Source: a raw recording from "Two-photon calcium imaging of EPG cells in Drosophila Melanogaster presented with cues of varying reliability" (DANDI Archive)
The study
The authors image EPG neurons, the head-direction (compass) cells of the Drosophila central complex, in head-fixed flies walking on an air-supported ball, and ask how cue reliability shapes the head-direction signal and how cues are combined and learned.

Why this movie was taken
It is one of many recordings with different cues and flies, not chosen for what it shows. Here a bright stripe rotates around an adult female (fly 65, 60D05/GCaMP7f) in open loop, regardless of her turns; its speed, direction and position are not in the file. GCaMP7f brightens with calcium, a proxy for activity. The protocerebral bridge, a row of glomeruli in which each half maps the full circle of directions, runs across the frame. Top: fluorescence, mean of 12 planes. Bottom: the same view, rise above each pixel's 20th percentile in the clip; leftover brain movement also shows there. 138 frames, 0 to 29.88 s, about 0.22 s apart, two volumes averaged per frame; rigid in-plane motion correction only, no bleaching correction. The view is rotated and may be mirrored; no scale. Cumulative heading at 0, 5, 10, 15, 20, 25 and 27 s: 0, 85, 102, 67, 53, 103, 93 degrees.

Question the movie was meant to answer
Does the spatial pattern of EPG activity in the bridge change during open-loop stripe rotation, and if so how, and how does it compare with the fly's own turning?

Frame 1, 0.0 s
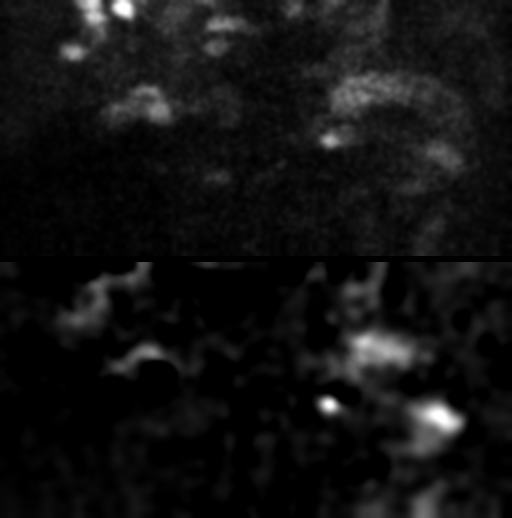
EPG neurons are the fly's compass cells. Each takes input in one wedge of the ellipsoid body and sends its axon to one glomerulus of the protocerebral bridge. From other work, local recurrent excitation and broad inhibition, partly through Delta7 neurons in the bridge, hold a single activity bump on the ring, which appears as one bump per bridge half. PEN neurons shift it when the fly turns, and inhibitory ring neurons carry visual input that tethers it to landmarks through plastic synapses. A stripe rotating regardless of her turns sets these two inputs against each other: the bump could follow the stripe, follow her turning, or switch between them.

At the start, EPG activity is already localized rather than uniform. In the more clearly resolved arched half, calcium is raised along the stretch from near the midline to the crest and, more strongly, at the far lateral end. Because the two ends of a half represent neighbouring directions, this could be one bump wrapping around, though two competing peaks or brain movement are possible. The opposite half shows a weaker patch. The compact bright spots outside the arch are probably cell bodies or neurites. One frame cannot show which cue is in control.

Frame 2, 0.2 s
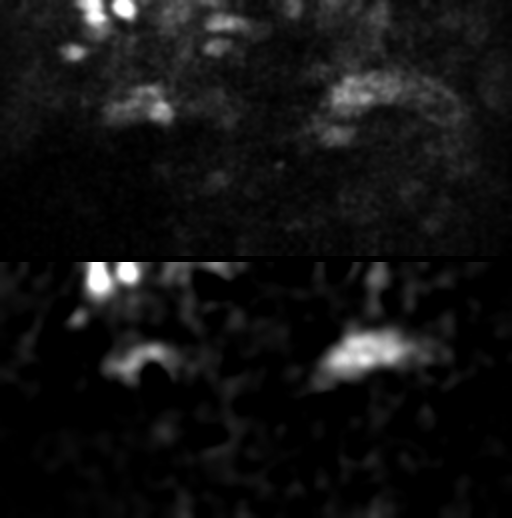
The EPG population now shows one activity bump in the arched half, spanning the glomeruli from near the midline to the crest. Calcium there is higher than at the start and reaches slightly further toward the midline, while the opposite half keeps its weaker patch, plausibly the partner copy of the same bump.

The strong signal at the far lateral end is gone within one 0.22 s step. GCaMP7f usually needs longer than that to lose so much signal after firing stops. The compact spot beneath the medial end also loses its peak, and the bright probable cell bodies outside the bridge rise at the same moment, so brain movement, perhaps in depth, is the likelier cause. The lateral peak therefore looks doubtful as neural activity, which weakens the wrapped-bump and two-peak readings in the first note. Movement may also explain part of the medial brightening, so this is not yet evidence that the bump moved with either the stripe or her turning.

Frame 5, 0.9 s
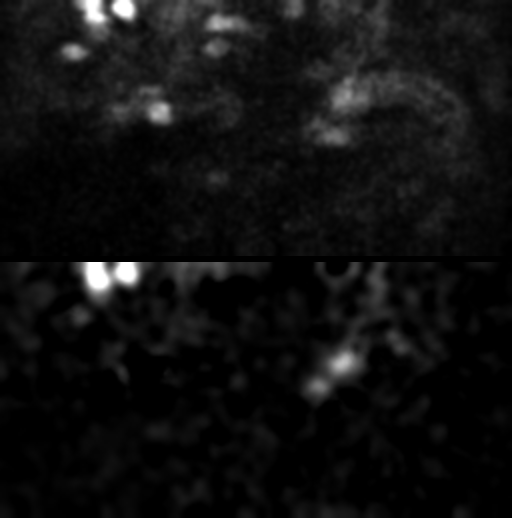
The EPG bump is weakening and narrowing, but unevenly. In the arched half, calcium at the crest falls by more than four fifths within 0.7 s, with a large drop in the first 0.2 s, while the stretch just medial to it keeps most of its signal. By 0.9 s only two small patches near the medial end stay raised. The opposite half's patch fades over the same period and is nearly gone.

The probable cell bodies stay bright throughout, so brain movement explains this gradual loss less well than the earlier abrupt one, and a real calcium change is likelier.

Losing the lateral part first and keeping the medial part is what the start of a shift toward the midline should look like, although no new peak yet replaces the lost crest signal, so loss of amplitude contributes or is still possible. Her heading has changed by only 20 degrees by 1 s, too little by itself to explain emptying the crest. The stripe, or drift between bump and heading, could contribute, and falling drive is a further possibility: in other flies bump amplitude varies with turning speed [PMC5440168].

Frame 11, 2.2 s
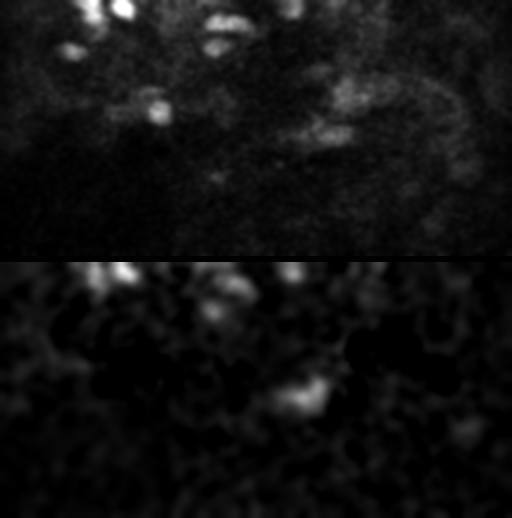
The EPG bump moves along the bridge toward the midline while the fly makes a large turn: her heading changes by 109 degrees between 1 and 2 s. In the arched half, calcium falls at the more lateral of the two medial patches after 1.1 s while the medial tip strengthens and spreads toward the midline. The handover is largely complete by 1.5 s, inside that turn. A weaker patch appears at the far lateral end at about 1.5 s, is clearest at 1.7 to 2.0 s and weakens by 2.2 s, as expected when a bump reaching one end of a half begins to wrap onto the other.

The opposite half loses its main patch. On parallel maps the partner of a medial-tip bump lies at that half's lateral end, which is dim in this view; a very faint rise does appear there from about 1.1 s. The bright pair of probable cell bodies dims as others brighten, consistent with differently tuned EPG cells taking over. The rest of the brain stays nearly still, so this is a real displacement.

The timing and size fit PEN neurons pushing the bump during a turn, as in flies turning in darkness [PMC5440168]. The stripe's position is unknown, so a visual push in the same direction is not excluded.

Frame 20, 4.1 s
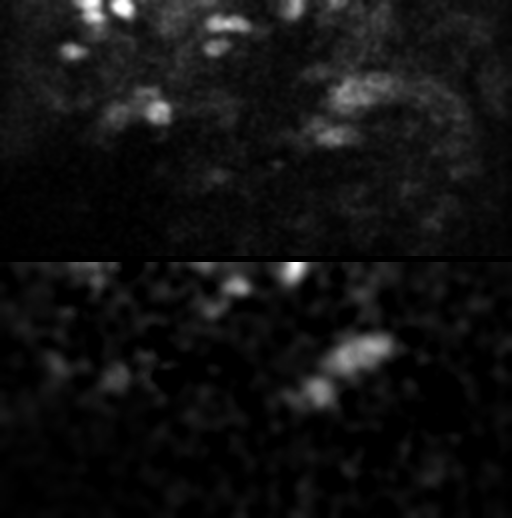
The EPG bump returns to the crest of the arched half, partly reversing its shift toward the midline, as the fly turns partly back: her heading goes from 124 degrees at 3 s to 80 at 4 s. The medial tip keeps its calcium until about 3.3 s, then weakens by 3.5 s as a faint crest signal appears. By 3.9 s the crest peak is strong, and by 4.1 s it has spread back medially while the tip partly recovers, leaving a broad bump with two parts. The crest peak forms before the stretch between fills in, so the activity may have jumped or re-formed rather than slid smoothly, though GCaMP lag blurs this.

A weak patch returns in the opposite half alongside the crest peak, at its lateral side. That is the expected partner for a bump lying between the tip and the crest.

An outward shift during a turn one way and a return during the turn back is what PEN-driven updating predicts. It argues against a steadily rotating stripe as the only drive, because that should carry the bump on in one direction. The stripe's path is unknown, so a visual contribution remains possible.

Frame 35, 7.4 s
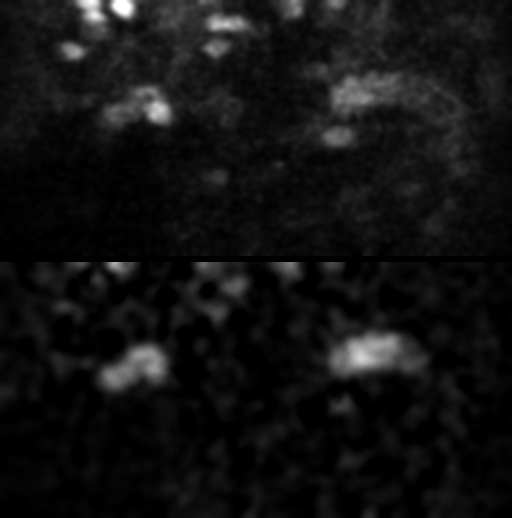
The EPG bump moves between the medial tip and the crest, and ends this interval with its clearest paired form so far: calcium is high at the crest of the arched half and in a matching patch in the opposite half. The crest signal is lost by 4.8 s, returns partly at 5.2 and 5.9 s and fades by 6.3 s, leaving mainly the medial tip. Both halves then light up together at 7.0 s and strengthen by 7.4 s as the tip signal nearly disappears.

The fly's turning is broadly in step. Her heading reaches 118 degrees at 6 s, just before the tip holds the bump alone, then falls to 102 at 7 s and 73 at 8 s as the crest takes over. As before, larger headings go with a more medial bump.

The opposite half's main patch rises with the crest but not with the tip. A tip bump's partner belongs at that half's dim lateral end, where a very faint signal is raised with the tip, strongest at 4.4 to 4.8 s, and is almost gone by 7.2 s. The tip therefore behaves as a real bump position.

PEN input during turns probably accounts for much of this exchange. The loss at 4.8 s comes while heading is near 80 to 85 degrees, so one-second heading does not explain every step.

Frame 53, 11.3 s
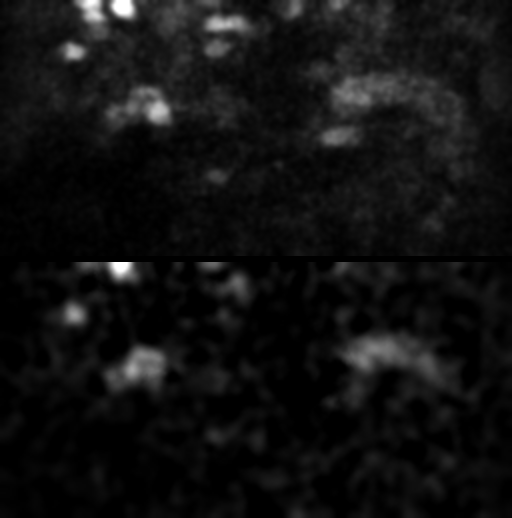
The EPG network holds a paired bump near the crest for about two seconds with one brief break, then lets it broaden and weaken. From 7.4 to 8.1 s and from 8.7 to 9.4 s, both bridge halves keep strong calcium in nearly the same glomeruli, as expected if recurrent excitation is sustaining one bump. Around 8.5 s both dip while the medial tip of the arched half briefly brightens, so the bump probably made a short excursion toward the midline.

By 10.0 s, the arched half's peak has fallen and activity has spread from the crest down its lateral arm. The opposite half loses lateral signal and gains a faint medial extension by 10.7 s, and both halves are weaker at 11.3 s. Lateral spread in one half with a medial move in the other is a small shift in the same angular direction, because the two maps run in parallel. The crest stays active, however, so broadening is clearer than displacement.

Staying near one place argues against continuous stripe tracking, unless the stripe moved little. Her heading stays between 66 and 102 degrees from 8 to 11 s, less than the roughly 45 degrees one glomerulus represents, which suits a nearly stationary bump. The lateral bias at 10.7 s fits her turn back from 102 to 66 degrees; the spread already present at 10.0 s does not.

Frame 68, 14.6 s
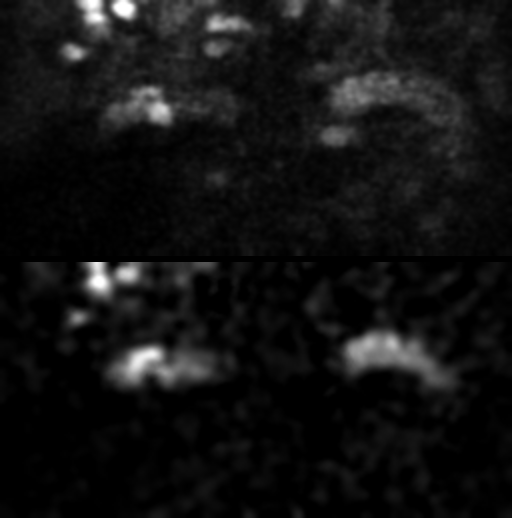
The EPG network keeps one paired bump near the crest, but it dips and recovers in both halves and rocks slightly along the bridge. Calcium is high at 11.8 s, low at 12.4 s, high again at 13.1 s, then sags to a second low at 14.2 s before recovering by 14.6 s. Some probable cell bodies stay bright through the 12.4 s dip, so a shared change in the network fits better than depth movement. Variable drive or conflicting input could cause it.

The lateral arm is weak from 13.7 to 14.2 s, when the bump sits at its most medial in this interval. By 14.6 s the opposite half has gained a clear medial extension, while the arched half is active from crest to lateral arm. These are matching directions on the parallel maps, so the bump has shifted or broadened laterally. A fainter version at 11.8 s had weakened by 13.1 s.

Her turning runs alongside: heading rises from 74 degrees at 12 s to 108 at 14 s, then falls to 67 at 15 s. The bump leans medially near the peak and laterally on the way back. The swing is only about one glomerulus, so a small rocking bump is what self-motion control predicts, with stripe influence not excluded.

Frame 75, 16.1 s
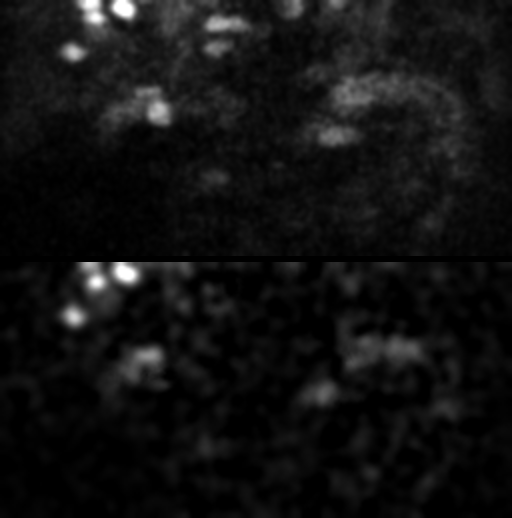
The EPG bump draws back from the lateral spread of 14.6 s to its usual glomeruli, then leaves them. The opposite half's medial extension fades from 14.8 s, flickers faintly, and is essentially gone by 16.1 s, while its main patch stays strong until about 15.5 s. The arched half stays active around the crest, with its lateral arm fluctuating before fading. Broadening was therefore transient.

The steepest joint loss comes between 15.7 and 16.1 s. The probable cell bodies remain bright, so a change in the bridge is likelier than depth movement. As the crest fades, a patch appears at 16.1 s beneath the arched half's medial end, at the medial tip seen in earlier exchanges. Losing the lateral side first and then lighting up medially is the order a small shift toward the midline would give, although the crest is still faintly active and overall amplitude is low, so falling drive probably contributes.

Her heading goes from 67 degrees at 15 s to 92 at 16 s, in the direction that accompanied medial shifts earlier. PEN input could therefore have nudged the bump, but 25 degrees is only about half a glomerulus, and stripe position is unknown.

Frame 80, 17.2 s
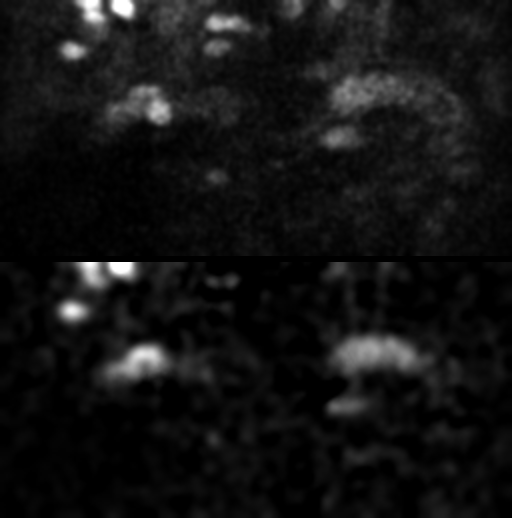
The EPG network rebuilds its paired bump at the crest in about a second. Crest calcium in the arched half bottoms out at 16.4 s, when the medial tip is at its strongest, then recovers together with the opposite half's patch at 16.6 s and is strong in both by 17.0 to 17.2 s as the tip fades. No peak is seen sliding along the bridge, so both halves changed mainly in strength, with a brief, weak bias toward the tip in between. The arched half's lateral arm and the opposite half's medial extension both stay weak, so the lateral shift of 14.6 s has not resumed.

The patch that appears at 17.2 s lies on the lateral side of a bright structure that itself moves slightly, unlike the medial tip signal. That particular patch is probably brain movement.

Her heading turns back from 92 degrees at 16 s to 74 at 17 s, the direction expected for a return from the tip to the crest, but the change is well under one glomerulus. Renewed drive, letting recurrent excitation amplify activity that had not been fully lost, explains the size of the recovery better. Re-forming in place argues against steady stripe tracking.

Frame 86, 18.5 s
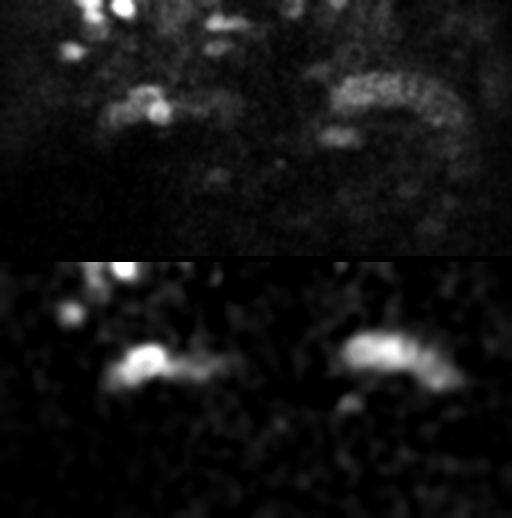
The EPG bump dips and then rebuilds both stronger and broader, spreading in the same angular direction in both bridge halves. Calcium falls by 17.7 to 17.9 s, more in the opposite half than at the crest of the arched half. At 18.1 s, while the crest is still weak, activity already reaches down the arched half's lateral arm and into the opposite half's medial extension. Both then brighten sharply by 18.3 s. The new directions are therefore recruited before the bump regains full strength, so this is more than a stronger bump looking wider.

This matched spread repeats the one at 14.6 s, making a brief pull toward a neighbouring direction likelier than brain movement. By 18.5 s the original glomeruli are again strongest and the opposite half's extension is still clear, so the bump has broadened or been nudged laterally, not rotated away.

Her heading falls from 74 degrees at 17 s to 61 at 18 s and is on its way to its lowest value since the first second, 26 at 19 s. Turning this way has gone with a lateral lean before, as turning the other way went with a medial shift, so PEN input during the turn is the likely push, with recurrent excitation then amplifying the bump. Stripe-driven input in the same direction is not excluded.

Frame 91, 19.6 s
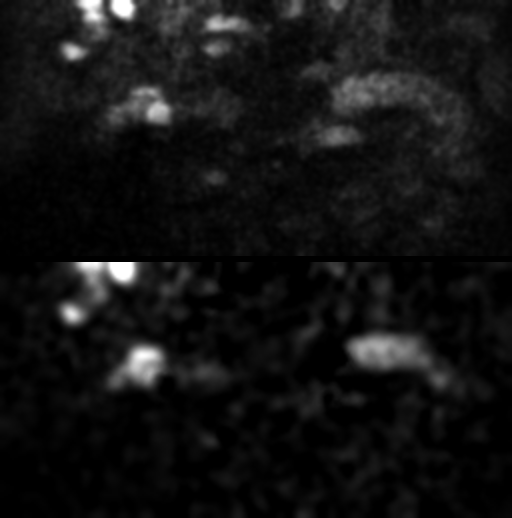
The EPG bump is narrowing back toward the crest in both bridge halves, so the spread at 18.5 s was another temporary lateral lean. It still spans the neighbouring glomeruli at 18.8 s. The opposite half's medial extension then drops sharply by 19.0 s and stays faint, while the arched half's lateral arm fades more gradually and is mostly reduced to a small patch by 19.6 s. The main peaks weaken but hold their positions.

Her heading reaches its lowest value, 26 degrees, at 19 s and is back to 53 by 20 s. The bump leans furthest laterally just before that minimum and withdraws as she turns back, so the matched loss in both halves fits the end of a PEN-driven push. Broad inhibition, probably partly through Delta7, would then suppress the flank while recurrent excitation sustains the centre. Falling overall drive could also drop the weaker flank below detection. Some probable cell bodies stay bright, arguing against a general loss of focus.

The swing from 61 to 26 to 53 degrees is less than one glomerulus, so a lean without rotation is about what self-motion should produce. It fits her turning better than steady stripe tracking, but stripe position is unknown.

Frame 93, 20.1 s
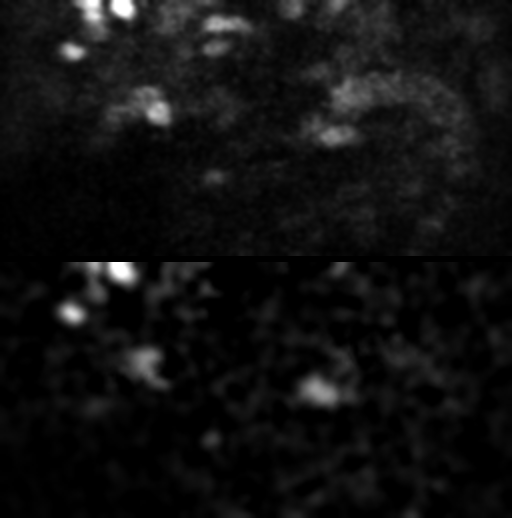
The EPG bump leaves the crest, and the arched half loses it faster than the opposite half. Crest calcium there drops clearly by 19.8 s and is nearly gone by 20.1 s, along with the last lateral-arm signal, while the opposite half's patch weakens but persists. A fall this quick is plausible for GCaMP7f if firing stopped abruptly. Some probable cell bodies stay bright, arguing against a general loss of focus.

The medial tip appears at 19.8 s and strengthens as the crest fades, the same exchange seen around 1.3, 6.3, 8.5 and 16.1 s. A real shift toward the midline should carry the partner laterally in the opposite half, and a very faint lateral signal does rise there at 20.1 s. The repeated, opposite changes at tip and crest make a hop of the bump toward the midline likelier than a pure collapse, although overall amplitude also falls.

Her heading moves from 26 degrees at 19 s to 53 at 20 s, the direction that has gone with medial shifts. However, at similar headings earlier the bump sat at the crest or further lateral, so her turning alone does not predict a jump this far. A brief unsampled turn, drift between bump and heading, or the stripe could account for it.

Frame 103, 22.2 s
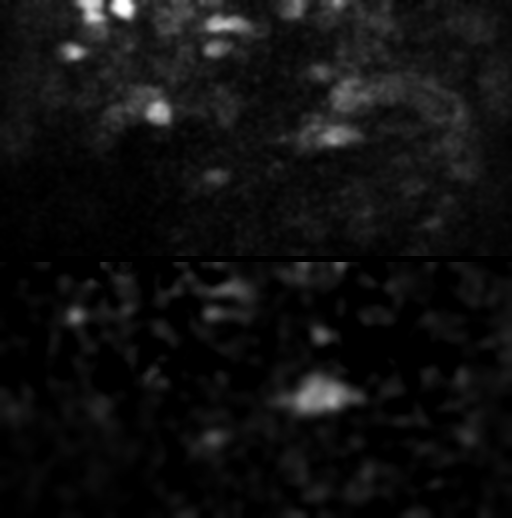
The EPG bump is back at the crest in both halves by 20.5 s, then moves off toward the midline as the fly makes her second large turn: her heading changes by 96 degrees between 21 and 22 s. Crest activity and its partner are strong until 20.7 s, weaker at 21.2 s and nearly gone by 21.6 s. The arched half's medial tip takes over from 21.4 s and broadens toward the midline through 22.2 s.

One of the main pair of probable cell bodies is still bright when the bump leaves the crest and fades only by 22.2 s, which fits slower somatic calcium following a real loss of firing. Others brighten weakly, as at 2.2 s, consistent with differently tuned EPGs taking over. In the opposite half, signal rises very faintly in the dim lateral region from 21.8 s, where the partner of a tip bump should be. The bright structure beside the tip hardly moves here, so brain movement does not explain the handover.

This repeats the shift during the turn between 1 and 2 s: same turning direction, similar size of turn, same destination. PEN input carrying the bump with her turning is the best explanation. The stripe could have pushed the same way, particularly if she was turning with it.

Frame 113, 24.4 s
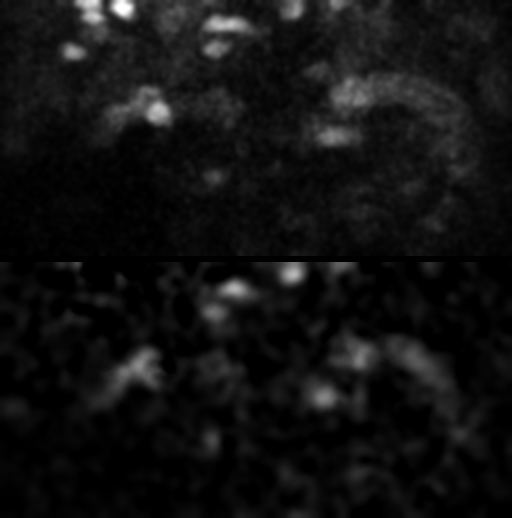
The EPG bump stays beyond the medial tip for about two seconds while the fly holds her new heading, then a weaker, broad paired bump reappears at the crest after she turns back. Heading is 155 degrees at 22 s, 148 at 23 s and 98 at 24 s. The medial tip keeps its calcium through 24.0 s. The far lateral end joins it by 22.5 s, peaks at 22.9 s and has weakened by 23.8 s, a stronger version of the 1.5 to 2.2 s episode. Repeated pairing of opposite ends, which represent neighbouring directions, supports a bump straddling the wrap point. A very faint lateral signal in the opposite half persists alongside.

Faint calcium extends up the lateral arm around 23.1 and 24.0 s, before arm, crest and opposite half brighten together at 24.4 s. The bump could have continued around the ring, perhaps pulled by the stripe. However, the tip never clears, and she turned back by about 50 degrees rather than onward, so a return by the way it came, with part of the bump left at the tip, fits self-motion better.

The main pair of probable cell bodies stays dim throughout while another group brightens from 22.5 s. This sustained exchange supports a real switch between differently tuned EPGs.

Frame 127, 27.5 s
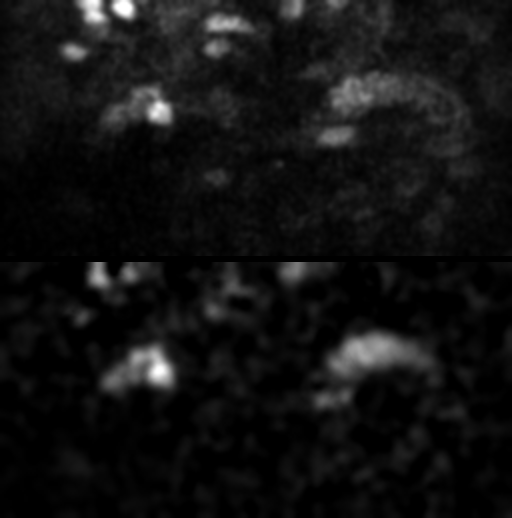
The EPG network cannot hold the bump that reappeared at 24.4 s. Activity stays split for over a second, then returns as a strong, compact pair at the crest. The arched half's crest brightens at 24.6 s and weakens by 24.9 s as the lateral arm fades. At 25.1 to 25.3 s the crest, lateral arm and far lateral end all carry signal, with the lateral end peaking at 25.3 s and a medial extension in the opposite half, so activity briefly spans much of the half. The opposite half keeps its patch until about 25.5 s. By 26.0 s mainly the medial tip remains, with a weak lateral end.

Both halves recover together from 26.4 to 27.0 s and strengthen by 27.5 s as the tip fades. Signal briefly links the tip to the crest, consistent with the bump sliding back from the midline, though regrowth by recurrent excitation would look similar. One group of probable cell bodies dims as the main pair brightens, which fits a switch between differently tuned EPGs.

Her heading stays between 93 and 103 degrees from 24 to 27 s, while the bump changes from split to compact and moves from tip to crest. Here her turning does not explain the change. Drift between bump and heading, falling drive or the stripe could.

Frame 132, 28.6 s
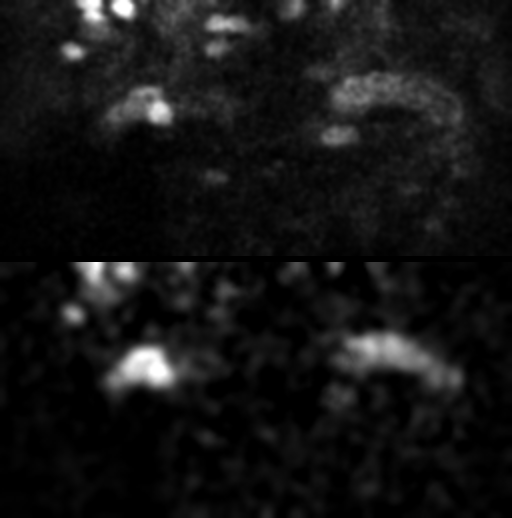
The EPG bump dips briefly at the crest, then rebuilds there and broadens, the third such episode. The arched half is weakest at 27.9 s and strong again by 28.1 s; the opposite half weakens only slightly, by 27.7 s, before brightening. Faint calcium already reaches the arched half's lateral arm during the dip and is clear by 28.1 s, when the opposite half gains only a faint medial extension. As at 18.1 s, a neighbouring direction is recruited before full strength returns, consistent with a brief PEN- or stripe-driven push that recurrent excitation then amplifies.

By 28.6 s, the crest has weakened from its 28.4 s peak and lost some of its medial edge while the arm stays active. The opposite half remains strong with no clear displacement, so a small lateral shift is possible but rotation is unsupported. No heading is given after 27 s to test self-motion.

The medial tip brightens during the dip at 27.9 s, together with a very faint rise in the opposite half's dim lateral region, and fades as the crest recovers. The bump may therefore have spread briefly toward the midline, although the bright structure beside the tip makes this small signal hard to separate from movement.

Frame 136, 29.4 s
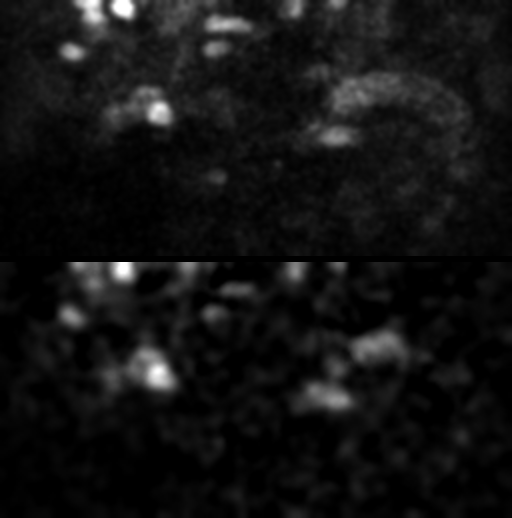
The EPG bump holds its broadened form for about half a second, then draws in and begins to move toward the midline. Calcium stays strong from the crest down the arched half's lateral arm until 29.0 s, while the opposite half's faint medial extension, clearest at 28.8 s, weakens. The arm fades at 29.2 s and is nearly silent by 29.4 s, leaving a weaker crest. The medial tip appears at 29.2 s and strengthens as the crest fades.

In the opposite half, the medial extension and the main peak lose proportionally more signal than the lateral flank. Lateral loss in one half with medial loss in the other is what a shift in one angular direction produces on parallel maps. A very faint rise in the opposite half's dim lateral region at 29.2 to 29.4 s agrees. Amplitude also falls in both halves, so weaker drive, with inhibition silencing the edges, probably contributes.

The main pair of probable cell bodies is dimmer than at 28.8 s while another group brightens, in keeping with differently tuned EPGs starting to take over. This is the medial exchange seen with her turns at 1 to 2 s and 21 to 22 s, but no heading is given after 27 s and the stripe's position is unknown, so the cause stays open.

